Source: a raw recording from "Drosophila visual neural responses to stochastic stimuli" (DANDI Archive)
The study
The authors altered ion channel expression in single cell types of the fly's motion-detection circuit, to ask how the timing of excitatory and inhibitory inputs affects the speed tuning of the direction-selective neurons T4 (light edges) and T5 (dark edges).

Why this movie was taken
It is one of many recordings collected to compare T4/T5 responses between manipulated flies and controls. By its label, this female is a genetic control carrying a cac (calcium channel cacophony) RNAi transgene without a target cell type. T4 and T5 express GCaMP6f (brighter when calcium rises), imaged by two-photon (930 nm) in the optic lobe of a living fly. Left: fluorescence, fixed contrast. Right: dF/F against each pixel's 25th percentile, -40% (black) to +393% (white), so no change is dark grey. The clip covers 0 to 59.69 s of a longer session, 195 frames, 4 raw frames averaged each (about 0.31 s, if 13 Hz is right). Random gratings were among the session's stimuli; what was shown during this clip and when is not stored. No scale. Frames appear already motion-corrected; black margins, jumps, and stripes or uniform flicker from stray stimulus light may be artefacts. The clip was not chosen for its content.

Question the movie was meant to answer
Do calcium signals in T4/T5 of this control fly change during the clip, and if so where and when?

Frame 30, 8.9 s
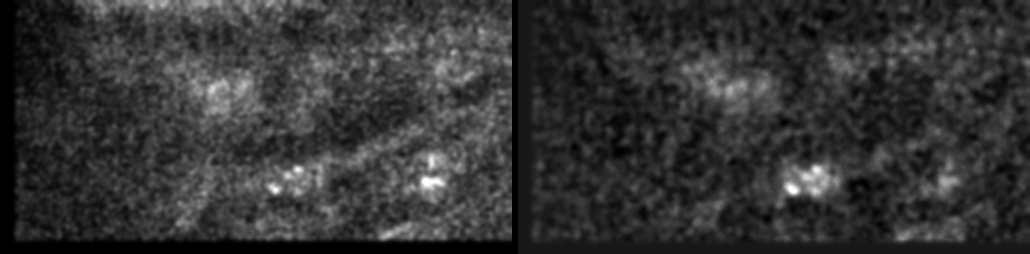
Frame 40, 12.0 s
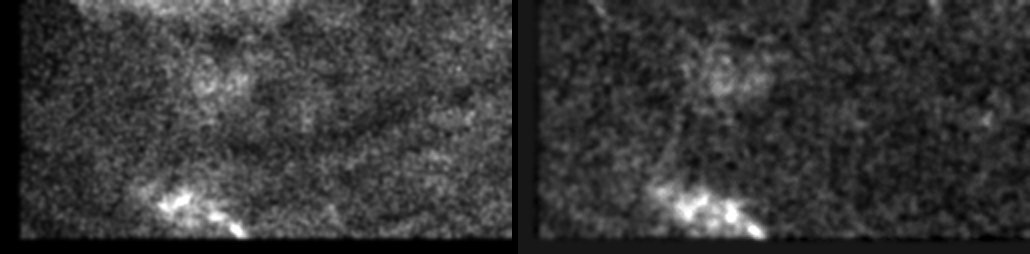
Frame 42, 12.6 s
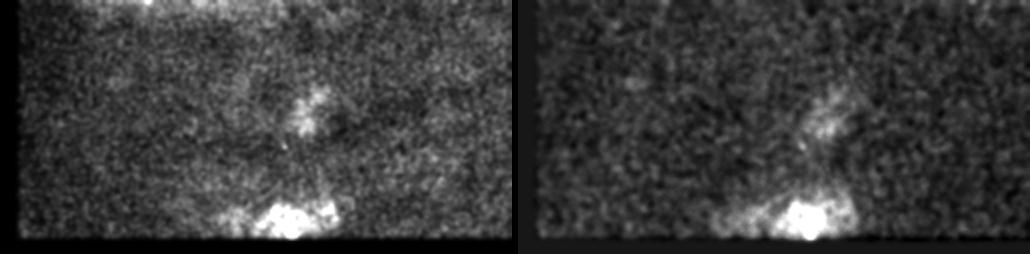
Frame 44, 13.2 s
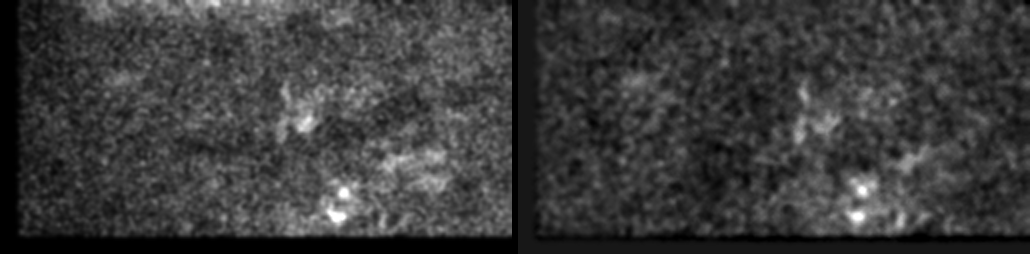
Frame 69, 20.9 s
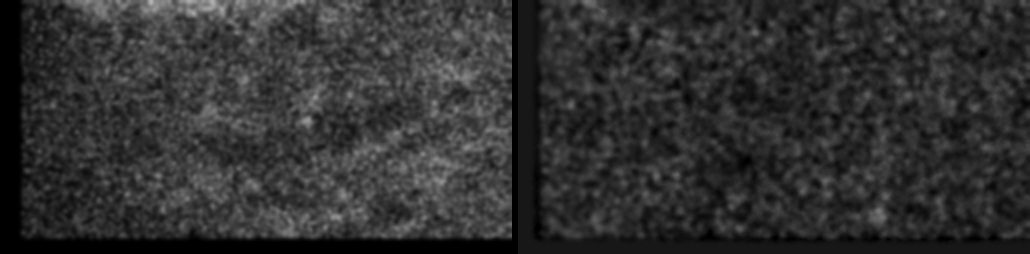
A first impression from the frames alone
A hidden two-level cycle: light level repeats about every 24.3 s, sweep direction about every 48.6 s. Seen in frames: uniform brightening starts at about 8.6, 32.9 and 57 s, roughly 24.3 s apart. Sweeps run toward the oblique band at 11.1 and 23.7 s and away from it at 32.9 and 45.8 s, and the starting group lights again at 59.7 s, 48.6 s after 11.1 s. Inference: the hidden sequence is probably bright edge then dark edge one way, followed by bright edge then dark edge the other way. The clip would then hold one full set of four edge conditions, separating T4-type from T5-type drive although both cells carry the same GCaMP6f. Against this, the uniform light jumps within about 0.6 s at its rises but falls slowly in the second bout, which does not simply match an edge crossing the screen.

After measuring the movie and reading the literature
Moving-edge test pattern restarts after 48.6 seconds
In six of six flies the image background brightens and darkens on one shared schedule while activity crosses the motion-sensing neurons one way and then the other, and the pattern begins again once after about 48.6 seconds, as expected from a routine test with moving light and dark edges.

T4 and T5 neurons form a map of visual space, so an edge crossing the screen should make activity cross the tissue, and a reversed edge should reverse it. What cannot be checked here comes first: no stimulus record exists, the clip ends 2.7 s into the active part of the second cycle, and no T4-only or T5-only fly is available. The 48.6 s figure therefore rests on one recurrence per fly.

What is seen is regular. In this fly activity crosses left to right at about 11-15 and 23-27 s, and right to left at 33-36 and 46-48 s. Across six flies, 23 of 24 sweeps have the expected direction; one, sweep 2 of other5, was not detected. The background steps up, down, up and down across the four sweeps in 24 of 24 cases and repeats at 23.4-24.6 s in 6 of 6 flies. The last pattern best matches that of 48.6-48.9 s earlier in 6 of 6 flies once slow drift is removed, narrowly in two; without drift removal one fly preferred 26.8 s. A schedule shared by six animals and three genotype labels comes from outside the fly.

In the main movie the background step is about 50 raw units in dim and bright tissue alike, as stray light would be. In other flies it varies with tissue brightness, so calcium or other signals are mixed in. A later paper apparently from the same group states that filters stopped stimulus leak, which is in tension with this reading. The reader's worry about a 0.6 s jump weakens in the main movie, where the dimmest pixels take 2.5-3 s, but timings in other flies are noisy. Frame averaging and the baseline could change the ramp's shape, but not create reversing sweeps.

The likeliest cause is light edge, dark edge, then both in reverse, about 12.15 s each. A wide bar or very slow square wave would look the same. Edge polarity is inferred from the background. Alternating T4 and T5 drive would follow, but the pixels do not show it: maps agree by direction (0.42) more than by polarity (0.22; neither 0.19), and same direction beats 'neither' in only 4 of 6 flies. Patches lit before the first sweep remain unexplained.

This is ordinary. Starting T4/T5 recordings with ON and OFF edges to sort terminals is published practice (PMC13211874; also PMC8769539, a check, and PMC10522332). The source paper could not be read. What is left is the timing in these files.

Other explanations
1. A wide bright bar or very slow square-wave grating drifting one way, then back: gives the same bright-then-dark edges and cannot be separated by these data. About 0.09.
2. Spontaneous or fly-generated waves: against, same schedule within about 1.1 s in 6 of 6 flies. Below 0.01.
3. Processing of the clip. Averaging four raw frames could blur or alias fast flicker, and a beat between projector and scan could make a slow brightness change; the dF/F baseline and lost black bands alter the right panel. None would make ordered, reversing sweeps; the background steps were measured in the left fluorescence panel with bands masked and the first-to-last onset match survives registration (mean r=0.66). About 0.02 for the whole pattern. The background ramp's exact shape could still be affected.
4. Background is diffuse calcium, not stimulus light: excluded as main cause in the main movie (slope 0.008), but contributes in most others. A later paper apparently from the same group says filters prevented stimulus leak, which counts against the stray-light reading. About 0.1.
5. Random order with a chance repeat: against, identical order in 6 of 6 flies; a fixed random seed beyond this block is not excluded. About 0.03.
(Rival 4 can hold together with the edge-block explanation, so the numbers need not sum to 1.)

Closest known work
Nearest: PMC13211874, opened: T4/T5 recordings 'always started by showing ON and OFF edges moving into four directions', used for automated ROI selection. Same: edges of both polarities at the start of T4/T5 recordings. Differs: four directions at 20 degrees/s, another group; here two sweep directions along the map are seen.
PMC10522332, opened: T4/T5 ROIs by light versus dark edges; no timing in the passages read.
PMC8769539, opened: GCaMP6f in T4/T5 terminals, ON and OFF edges, pixels sorted by contrast, direction and layer; order pseudo-random.
PMC5047565, opened: T4/T5 terminals respond in regions by direction; gratings, not edges.
PMC7502748 (recalled as Agrochao 2020): not readable.
Left as new: only the order and timing in these particular files, which is stimulus bookkeeping, not biology.

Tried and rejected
Threshold timing of the background without proper masking: unreliable in other5 and other6; replaced by masked steps. Lag matching without drift removal: other2 misplaced at 26.8 s; repeated. Single-peak slope fits: fail where two layers respond together or activity is faint; replaced by a line scan with between-sweep controls. Fine-scale maps for T4/T5 separation: same direction 0.22, same polarity 0.12, neither 0.11; no support for polarity sorting, though the same measure did find the first-to-last onset repeat (0.55). Earlier claim that light steps are additive in every fly: withdrawn; clear in the main movie only.

